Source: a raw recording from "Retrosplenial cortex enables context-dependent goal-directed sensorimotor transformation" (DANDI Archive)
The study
Thirsty head-fixed mice learn to lick for water within 1 s of a 3 ms deflection of one whisker, but only while one of two background noises plays (alternating every 20 trials). Licking after a 10 ms tone is always rewarded. The authors ask how context changes the flow of cortical activity from sensation to movement.

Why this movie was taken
It is one of many recordings, a calcium-insensitive control. Awake mouse PB194 (female, C57BL/6, P52) carries GFP (line inferred), so changes reflect blood, movement or stray light, not calcium. One panel shows left dorsal cortex through the cleared skull, as dF/F: anterior right, lateral up, midline along the bottom; the top right corner is outside the brain. Single cells are not resolved. Pixels are 27.8 µm, enlarged 2x. Each of 200 frames averages 15 raw frames (0.15 s), spanning 0 to 29.85 s. Each pixel's 25th percentile is subtracted; grey runs from -2.4% to +5.1%. Light smoothing; no haemodynamic, motion or bleaching correction. Pink noise plays (whisker not rewarded): whisker deflection at 2.9 s, first lick about 3.3 s, no water; no-stimulus trials at 11.8 and 19.6 s, no lick response. Other movements are not listed. The excerpt was not chosen for its content.

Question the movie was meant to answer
What brightness changes, if any, appear without a calcium signal, where, and when relative to the trial events?

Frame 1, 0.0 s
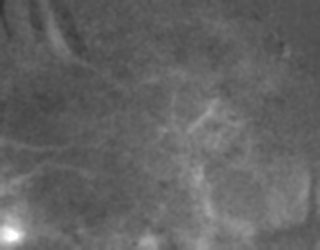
The system is the left dorsal cortex of an awake mouse, a sheet of neurons fed by pial arteries and drained by veins running toward the midline sinus. Its cells carry GFP, which does not respond to calcium, so neuronal firing cannot brighten it directly. Haemoglobin in the overlying vessels absorbs both the excitation and the emitted light, so more blood dims the fluorescence and less blood brightens it. Active cortex normally draws in extra flow through arteriolar dilation over about a second, and arousal and movement also shift vascular tone across the hemisphere. The coming whisker deflection, lick and no-stimulus trials therefore test how much of a "response" blood and motion can produce alone.

Before any stimulus, most of the cortex sits close to or slightly above its low reference, with no focus suggesting a whisker-area event. The vascular tree stands out instead: branching posterior vessels and central and medial segments are modestly brighter, consistent with narrower vessels or less blood than at their reference. Posterolaterally, bright and dark bands lie side by side, which better fits a slight vessel displacement, though a calibre change is possible. The intense spot at the posterior midline could be sinus blood, motion or stray light; one frame cannot decide.

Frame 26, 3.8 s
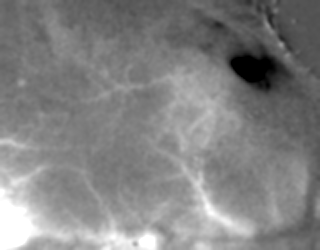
Within about half a second of the first lick, blood and tissue position have changed across the hemisphere, and with GFP none of it can be calcium. At 3.8 s an anterolateral patch has fallen below -2.4% while the posterior midline exceeds +5.1%; medial vessels and surrounding cortex brighten too. The likely driver is movement: licking can shift the brain under the skull (PMC12119086), and in other work movement onset quickly lowers haemoglobin in the large veins beside the sinus (PMC11931294). The posterolateral paired bands have faded and fringes appear at the lateral brain edge, which supports displacement. Another recording of this mouse shows the same patch, midline flare and bright anteromedial vessel around a rewarded lick with no whisker deflection near it.

Blood volume was already changing before the trial. Cortex and central vessels brightened to about +1.4% at 0.8 s, then dark patches formed over central and anterior cortex by 1.4 s, probably spontaneous constriction followed by dilation. From 2.7 s, just before the whisker deflection, a dark focus deepened between the whisker and tongue/jaw areas while the anterolateral region brightened; neither onset can be whisker-evoked, though an unlisted or preparatory movement is possible. The midline spot was already waxing and waning.

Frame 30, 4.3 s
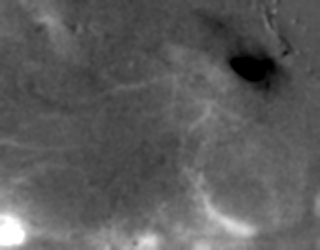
Blood is probably returning to the cortex about 1 s after the first lick, since the hemisphere-wide brightening reverses within half a second. The GFP signal holds until about 3.9 s, then dims steadily to near or slightly below reference, lowest in central-medial cortex. Thin surface branches lose their bright contrast, as expected if they refill, while one thick anteromedial vessel stays bright and the posterior midline spot shrinks. Relaxation after movement would let displaced blood return; arteriolar dilation driven by licking or arousal could add to it, and the timing suits both. The dimming is too broad to be a whisker-specific hyperaemic response.

The anterolateral patch behaves differently: it is largest near 3.9 s and then shrinks only slightly, keeping its outline. This separates it from the global recovery, and suggests a sustained local shift, pooled blood or blocked light rather than a brief twitch. Its depth is hidden below the display floor, so partial recovery could go unseen.

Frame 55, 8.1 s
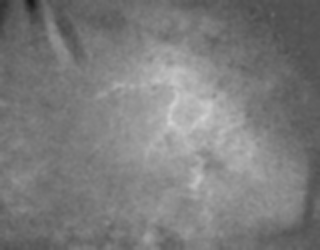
Arterioles in central-medial cortex probably dilate and then narrow again, giving the clearest haemodynamic event so far. By 5.6 s, 2.7 s after the whisker deflection and about 2.3 s after the first lick, fine vascular branches and the tissue around them dim strongly. The branches lack paired bright edges, and a nearby straight vessel stays bright, so inflow explains this better than displacement or altered light. The timing fits hyperaemia driven by licking or arousal, and a closely similar dark pattern follows a lick in another recording of this mouse; a whisker contribution or spontaneous vasomotion remains possible.

Blood volume then falls in two steps. Lateral cortex recovers by 6.3 s and brightens to 6.8 s, dips at 7.2 s, and by 8.1 s central and anterior cortex exceeds reference with its vessels bright. This is consistent with a post-dilation undershoot, though the dip suggests a second influence.

The anterolateral dark patch was gone by 5.0 s, so it was briefer than "sustained" implied, favouring movement or blocked light. Between 6.3 and 6.8 s the posterior midline spot turns from bright to dark, the curved anteromedial vessel darkens with it and the posterolateral paired bands strengthen; the spot is bright again by 7.2 s. Brief venous filling with another small brain shift would explain all three.

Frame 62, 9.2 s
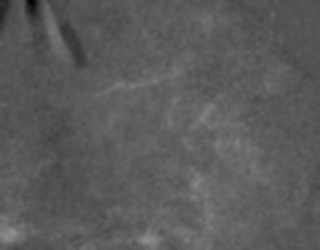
Blood probably refills the cortex quickly, returning GFP from a bright state to near reference. Central and anterior cortex stays bright through 8.4 s, while posterior cortex is already dimming; most of the fall then occurs by 8.7 s and is nearly complete by 9.0 s. A curved anteromedial vessel stands out at 8.7 to 8.9 s and then fades, as if it refills, or regains its position, after the tissue around it. The thin central branches also lose contrast.

This fall is fast for arteriolar tone alone. The posterior midline spot also flares between 8.4 and 8.9 s while the fringe at the anterior edge changes, as around the lick, so an unlisted movement probably contributed. No trial event occurs here. The bright state at 8.1 s may therefore owe more to movement than to the post-dilation undershoot I proposed.

The posterolateral dark band deepens as the midline spot grows, so the two do not simply trade off, as the earlier shift might have suggested.

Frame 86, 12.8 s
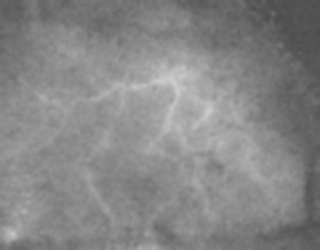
Blood in the medial draining vessels probably fills and empties repeatedly before the whole hemisphere brightens. The posterior midline spot and curved anteromedial vessel dim together at 9.3 and 9.9 s, then brighten together from 10.1 to 10.4 s while an anterolateral dark patch appears; by 10.5 s the patch is gone, and central cortex dims by 10.9 s. At 11.3 to 11.6 s the spot and vessel are both dark, the vessel along its length with fine branches, which suggests venous filling more than displacement. Body movement is a plausible driver, since in other work movement onset quickly changes the blood held in large draining veins (PMC11931294); the posterolateral bands fade by 9.9 s.

Cortex then brightens by 12.2 s and further by 12.8 s, while the area outside the brain barely changes, arguing against a lamp fluctuation. Bright central branches fit reduced blood volume, perhaps venous emptying followed by arteriolar constriction. The brightening straddles the no-stimulus trial at 11.8 s, so it could mimic a cortical response there; the venous dimming began earlier. The spot's pairing with the vessel favours sinus blood over stray light.

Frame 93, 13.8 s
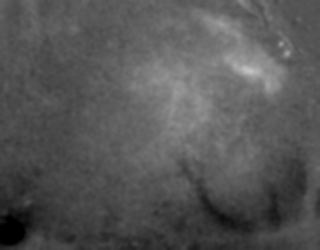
Veins near the midline probably engorge during another unlisted movement, ending the bright, low-blood state. Cortex stays bright to 13.2 s, with only the posterior midline spot and posterior branches fading. The spot turns dark by 13.5 s; by 13.7 s the curved anteromedial vessel darkens along its length without a paired bright edge, favouring filling over displacement, as at 11.6 s. Most of the hemisphere dims by 13.8 s, posterior cortex first and central-anterior cortex last, too fast for arteriolar dilation alone.

The brain or neighbouring tissue also moves, since paired lines and bright points sharpen at the anterolateral brain edge. There a cortical patch brightens between 13.5 and 13.7 s while the midline darkens, the reverse of 3.8 and 10.4 s. This opposition suggests one mechanical driver, perhaps brain tilt or pressure moving blood from one region to the other. No trial event coincides, so in a calcium recording the patch could pass for frontal activation.

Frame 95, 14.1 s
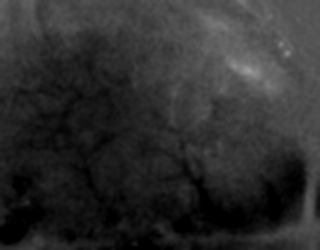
Blood now fills the dorsal cortex well beyond the midline veins, so venous engorgement has probably spread into their tributaries and the tissue they drain. In 0.3 s the GFP signal falls across posterior, medial and central cortex, diffusely by 14.0 s, with dark branching vessels standing out by 14.1 s. The curved anteromedial vessel broadens and joins darkened finer branches, while anteromedial cortex reaches the display floor. Veins darkening before tissue and tributaries suggests back-pressure from body tensing. Arteriolar dilation, perhaps begun by the earlier movement, could add to it, since veins and arterioles are not identified here.

The area outside the brain barely changes, arguing against lamp dimming, and the mostly unpaired dark branches favour filling over displacement. A central vascular loop still stays brighter than its surroundings, so filling is uneven.

The anterolateral patch also fades, though it remains the brightest cortex. That weakens my suggestion of a simple exchange with the midline: a global blood-volume rise now dominates.

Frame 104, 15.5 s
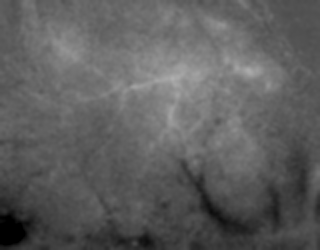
Blood volume peaks across the dorsal cortex near 14.4 s and then clears, first from lateral and last from medial cortex. The darkness spreads laterally by 14.4 s, erasing the anterolateral patch, and holds until about 14.7 s. Most of the recovery takes the next 0.6 s, leaving cortex above reference. The area outside the brain dims slightly if anything, arguing against a brighter lamp.

Vessels now separate into two behaviours. Central branches turn brighter than the tissue around them from 15.0 s, with no clear dark partner, so they probably hold less blood. The curved anteromedial vessel narrows but stays dark, as do the posterior midline spot and a short anterior vessel. The likely reading is arterioles constricting while veins near the midline drain last, perhaps as venous pressure falls after movement, though slight displacement could contribute. This supports venous back-pressure at 14.1 s more than arteriolar dilation alone. No listed trial event coincides.

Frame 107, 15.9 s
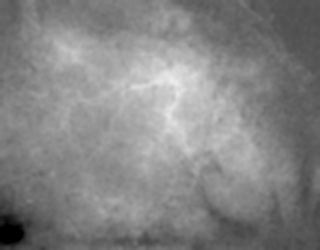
Blood continues to leave the cortex, most strongly around the central branching vessels and now also medially. Most of the brightening comes after 15.6 s, while the area outside the brain barely changes, again arguing against a lamp change. The curved anteromedial vessel stays dark over its medial length, keeping about two thirds of its contrast, while its lateral end clears faster; it does not move visibly. This supports late venous drainage toward the midline. The central branches brighten along with a broad halo of tissue, so constricted arterioles probably feed a bed that is itself emptying; the rise is fast for arteriolar tone alone, so falling venous pressure likely contributes.

The posterior midline spot shrinks slightly but stays at the display floor. It and the still-dark vessel probably both hold venous blood, which fits the sinus reading, although its true depth is hidden.

The anterolateral streak fades as central cortex brightens, probably from slight brain resettling or local refilling. This low-blood state resembles 12.8 s, but here no trial event is near, so it needs no stimulus.

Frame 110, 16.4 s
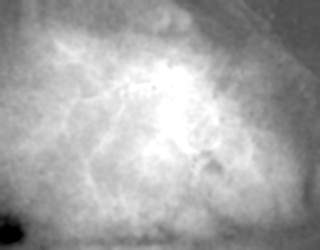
The cortex keeps losing blood, and arterioles in the central tree have probably constricted further. GFP brightens steadily through the half second, and the region around the main central branches passes +5.1% by 16.4 s; the display ceiling there hides the vessel outline. Thinner branches running posteriorly and medially also become brighter than their surroundings without an obvious dark partner, so the low-blood state now involves more of the tree. The area outside the brain barely changes, again arguing against a lamp change.

The curved anteromedial vessel has faded to about half its 15.5 s contrast but is still darker than its tissue, and the posterior midline spot stays at the display floor. Venous blood therefore probably lingers near the midline after the rest of the cortex has emptied. Cortex nevertheless keeps brightening, which shifts the balance toward reduced inflow, perhaps noradrenergic constriction after arousal; in other work norepinephrine contracts arterial muscle, though its net effect on flow varies (PMC12516802). Falling venous pressure may still help.

No trial event is near, yet this central focus could pass for strong cortical activation in a calcium recording.

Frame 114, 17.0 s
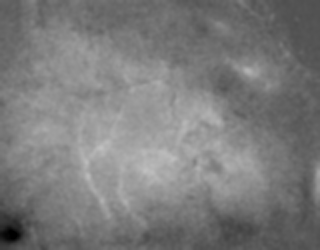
Blood refills the dorsal cortex, cutting the low-blood state by half in under half a second. The central focus widens slightly at 16.5 s, then mean GFP dims from about +3.7% to +1.7% by 17.0 s, still above reference, with the strongest fall around the central tree. One short central vessel turns from bright to dark, passing through a paired bright-dark edge at 16.8 s, so filling has probably begun there, perhaps with slight displacement. The medially running posterior branches stay brighter than their tissue, so narrowed vessels there have probably not fully reopened.

This is fast for arteriolar relaxation alone. An anterolateral streak brightens from 16.8 s as points sharpen along the brain edge, and a bright strip grows at the anterior margin, as in the movement near 13.7 s; another unlisted movement probably drives blood back. Here, though, the curved anteromedial vessel does not clearly darken first and the posterior midline spot shrinks, which weakens venous back-pressure and a fixed anterolateral-midline opposition. No trial event coincides.

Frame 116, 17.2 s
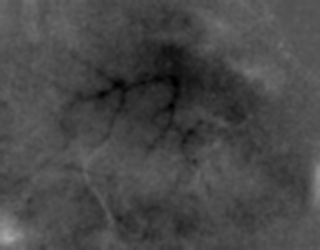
Blood is filling the central vascular tree, probably as its constricted arterioles reopen. In about 0.3 s mean GFP falls from +1.7% to -0.5%, and by 17.2 s the main branches are far darker than the tissue around them. The lateral trunk and its bend are dark by 17.1 s, before the finer medial branches; one is dark near the trunk but still bright farther medially. This order fits inflow or dilation spreading outward from middle cerebral artery branches, which enter from the lateral side, though arteries are not identified here and the tissue itself dims almost simultaneously.

The area outside the brain barely changes, and the dark branches lack paired bright edges, so filling explains them better than displacement. The curved anteromedial vessel loses its dark contrast as the tree fills, which suggests that the tree is arterial and the curved vessel venous. The speed still suggests help from a pressure change or movement: the posterior midline spot flips from dark to bright while the anterolateral streak fades.

The filling overlaps only partly with 5.6 s, when finer, more medial branches darkened and the lateral trunk hardly did. No trial event is near, so neither whisker deflection nor a trial is needed to produce it.

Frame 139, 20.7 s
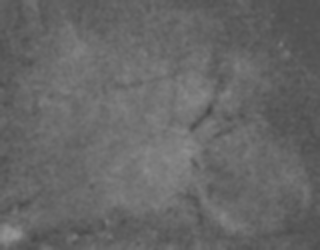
Arterioles of the central tree probably finish dilating between 17.6 and 17.9 s and then narrow. Filling reaches the finest posterior and medial branches, and the straight posterior vessel that was still bright at 17.2 s turns dark, which supports the lateral-to-medial spread I proposed. The dark branches also thicken without bright partners, as expected from dilation. By 18.5 s most have thinned sharply, fast enough that falling pressure may help.

A short oblique vessel anterior to the tree behaves separately. It stays dark, then broadens at 18.9 s as anterior cortex dims, just after an anterolateral patch brightens at 18.6 s, and clears slowly to 20.7 s, so it probably belongs to another arterial territory or is a slower-emptying vein.

The no-stimulus trial at 19.6 s falls on a plateau. Soon afterwards the posterior midline spot darkens briefly (19.8 s), an anterolateral patch brightens with sharpened edge points (20.0 to 20.3 s), and from 20.1 s blood volume falls, leaving cortex diffusely bright by 20.7 s while the area outside the brain does not brighten. No lick response is recorded, so an unlisted movement probably drives this, yet both the patch and the later brightening could pass for a trial response.

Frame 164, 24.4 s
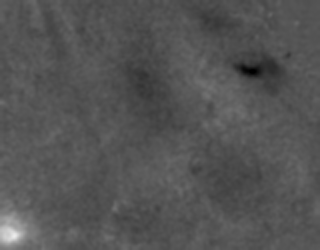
Blood returns to the dorsal cortex in steps, first posteriorly and then in an anterior territory, while movement probably shifts the brain. Cortex is still bright, with low blood volume, at 21.3 s; by 21.6 s posterior and medial tissue dims, the central branches and short oblique vessel darken further, and an anterolateral patch brightens. Most cortex brightens again by 22.8 s, but a broad dark zone then surrounds the oblique vessel, deepest near 23.4 s. This looks like regional hyperaemia, probably arteriolar dilation, and modestly supports a separate vascular territory there. It mostly clears by 23.7 s, quickly enough that displacement may contribute, and new faint dark zones follow in anteromedial cortex at 24.0 s and over the central tree by 24.3 s.

By 24.4 s the oblique vessel has almost lost its contrast, and the anterolateral patch has turned sharply dark. A point at the brain edge also turns from bright to dark, favouring displacement over local inflow. The posterior midline spot brightens together with the patch at 21.6 and 23.7 s, dips at 24.0 s, and is bright again opposite the dark patch by 24.3 s. The two can therefore move together or apart, so one fixed tilt does not explain them. No listed trial event is near, so the dark patch is not specific to the whisker-trial lick.

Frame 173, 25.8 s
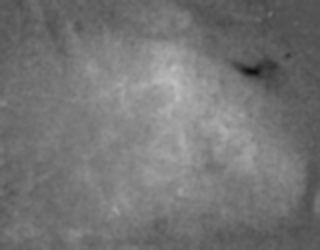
Blood again leaves the dorsal cortex, and the central arterioles probably constrict, opening another low-blood state. The dark zone over the central tree, a brief local rise in blood, has cleared by about 25.1 s. GFP rises first in a band of anterior-central cortex at 24.6 to 24.9 s, then spreads across central cortex. From 25.5 s the curved central branches emerge brighter than their tissue, without clear dark partners, and by 25.8 s they stand out, so narrowing fits better than displacement. The rise takes over a second, slow enough for arteriolar tone, and the area outside the brain barely changes, arguing against a lamp change.

The movement-linked features follow another course. The anterolateral dark patch enlarges by 24.9 s and still has a dark core at 25.8 s, whereas the posterior midline spot fades from 25.5 s and is gone by 25.8 s. Their separation again argues against a single tilt moving both. No listed trial event is near, so this central brightening needs no stimulus.

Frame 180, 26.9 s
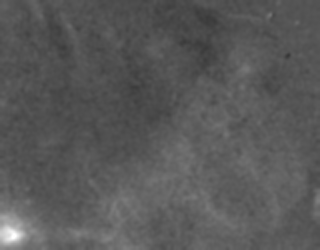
Blood is probably refilling the dorsal cortex from posterior to anterior, ending the low-blood state over about 1 s. Cortex is still bright at 25.9 s; posterior cortex then dims by 26.1 s and central cortex by 26.4 s, while anterior and medial tissue fades last and stays slightly above the lateral cortex at 26.9 s. The central branches lose their bright contrast, with only faint dark traces, so their arterioles have probably returned toward reference calibre rather than dilated as at 17.2 s. The area outside the brain barely changes, arguing against lamp dimming.

Movement probably starts the change: at 25.9 s the anterolateral dark patch almost vanishes as the posterior midline spot flares. The spot nearly disappears at 26.6 s and flares again at 26.9 s, too fast for arteriolar tone. A small anterolateral bright point is clearest while the spot is weak, but the first flare coincided with loss of the dark patch, so their opposition is not fixed. No listed trial event coincides.

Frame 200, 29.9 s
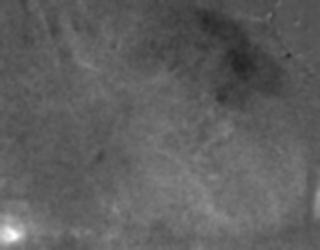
Movement or a venous pressure swing probably now moves blood and brain back and forth, on top of slower arteriolar narrowing. Central branches emerge brighter than their tissue at 27.3 s and cortex brightens to 28.1 s, gradual enough for constriction. At 28.2 to 28.4 s the posterior midline spot and curved anteromedial vessel are both dark; from 28.5 to 28.8 s both are bright while central and lateral cortex dims and an anterolateral patch darkens sharply. Both darken again at 29.4 s, as bright central branches return and the patch weakens, then brighten by 29.9 s as it deepens slightly. Reversals within half a second are too fast for arteriolar tone.

This repeated pairing continues the shared venous filling and emptying seen through the recording, though displacement could contribute. The anterolateral opposition also recurs, but the patch stays dark from 28.7 s and only its depth varies. No listed trial event is near: GFP alone yields focal and widespread changes from blood and movement, with none clearly specific to the whisker.

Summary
Blood and movement shape this cortex's GFP signal: haemoglobin absorbs light, so filling dims the tissue and emptying brightens it. At 0 s cortex was near reference, and it brightened at 0.8 s before any event. Within half a second of the first lick, the hemisphere brightened and an anterolateral patch darkened (3.8 s), probably from brain displacement or blood being squeezed out. Fine central-medial branches filled by 5.6 s, and low blood volume followed by 8.1 s. Cortex brightened again around 12.8 s, then a deep filling, dark first near the midline, peaked near 14.4 s. Cortex emptied by 15.9 to 16.5 s, with bright central branches that probably reflect constricted arterioles, while midline veins stayed dark. A larger central tree filled at 17.0 to 17.9 s, its lateral trunk before its medial branches, then thinned; at 20.7 s a short oblique anterior vessel was still dark. Weaker cycles followed. Between 28.2 and 29.9 s the midline spot reversed repeatedly while an anterolateral patch deepened and weakened, too fast for arteriolar tone alone. Arteries, veins and movements were inferred, not measured.

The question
Partly answered. Without a calcium signal, brightness still changes widely and focally, often reaching the display limits of -2.4% and +5.1%. Changes occur at the midline, in anterolateral cortex, over the central tree and across the hemisphere. Some followed the lick: brightening with a dark patch at 3.8 s, then vascular dimming at 5.6 s. Another recording of this mouse repeats that sequence around a rewarded lick with no whisker deflection near it, which favours licking or movement as the driver. No whisker-area focus began after 2.9 s; a dark focus near whisker cortex and an anterolateral brightening both started at 2.7 s, before the deflection. Brightening straddled the no-stimulus trial at 11.8 s, and a frontal patch and general brightening began about half a second after the one at 19.6 s, so both could be mistaken for responses. Equally strong changes at 14.4, 16.4 and 17.2 s matched no listed event. One whisker trial and unlisted movements prevent firm attribution, and blood and motion cannot be fully separated.

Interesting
1. The central tree darkened from its lateral trunk toward finer medial branches within about 0.8 s, although the tissue dimmed almost at once everywhere. In other work stimulus-evoked dilation travels upstream toward pial arteries (PMC7481125), so a trunk-first order may instead reflect a pressure wave or a drive to the parent artery. Confidence is low to moderate for the order and low for the mechanism. Two-photon measurement of diameter and flow in identified arteries would test it.

2. The posterior midline spot and curved anteromedial vessel rose and fell together through most of the recording, and both stayed dark at 15.9 to 16.4 s, when the rest of the cortex had emptied. Movement may change the blood held in draining veins, which lose haemoglobin early at locomotion onset in other work (PMC11931294), with displacement adding to it. Confidence is moderate for the pairing and low for the cause. Body video, abdominal muscle recordings and brain-motion tracking, alongside venous imaging, would help.

3. Low-blood states recurred every few seconds (near 0.8, 8.2, 13, 16.5, 21, 25.8 and 28 s). Spontaneous vasomotion or arousal-linked constriction could set this pace. Confidence is low in 30 s. Longer recordings with pupil size, haemoglobin-sensitive reflectance and noradrenergic blockade would test it.

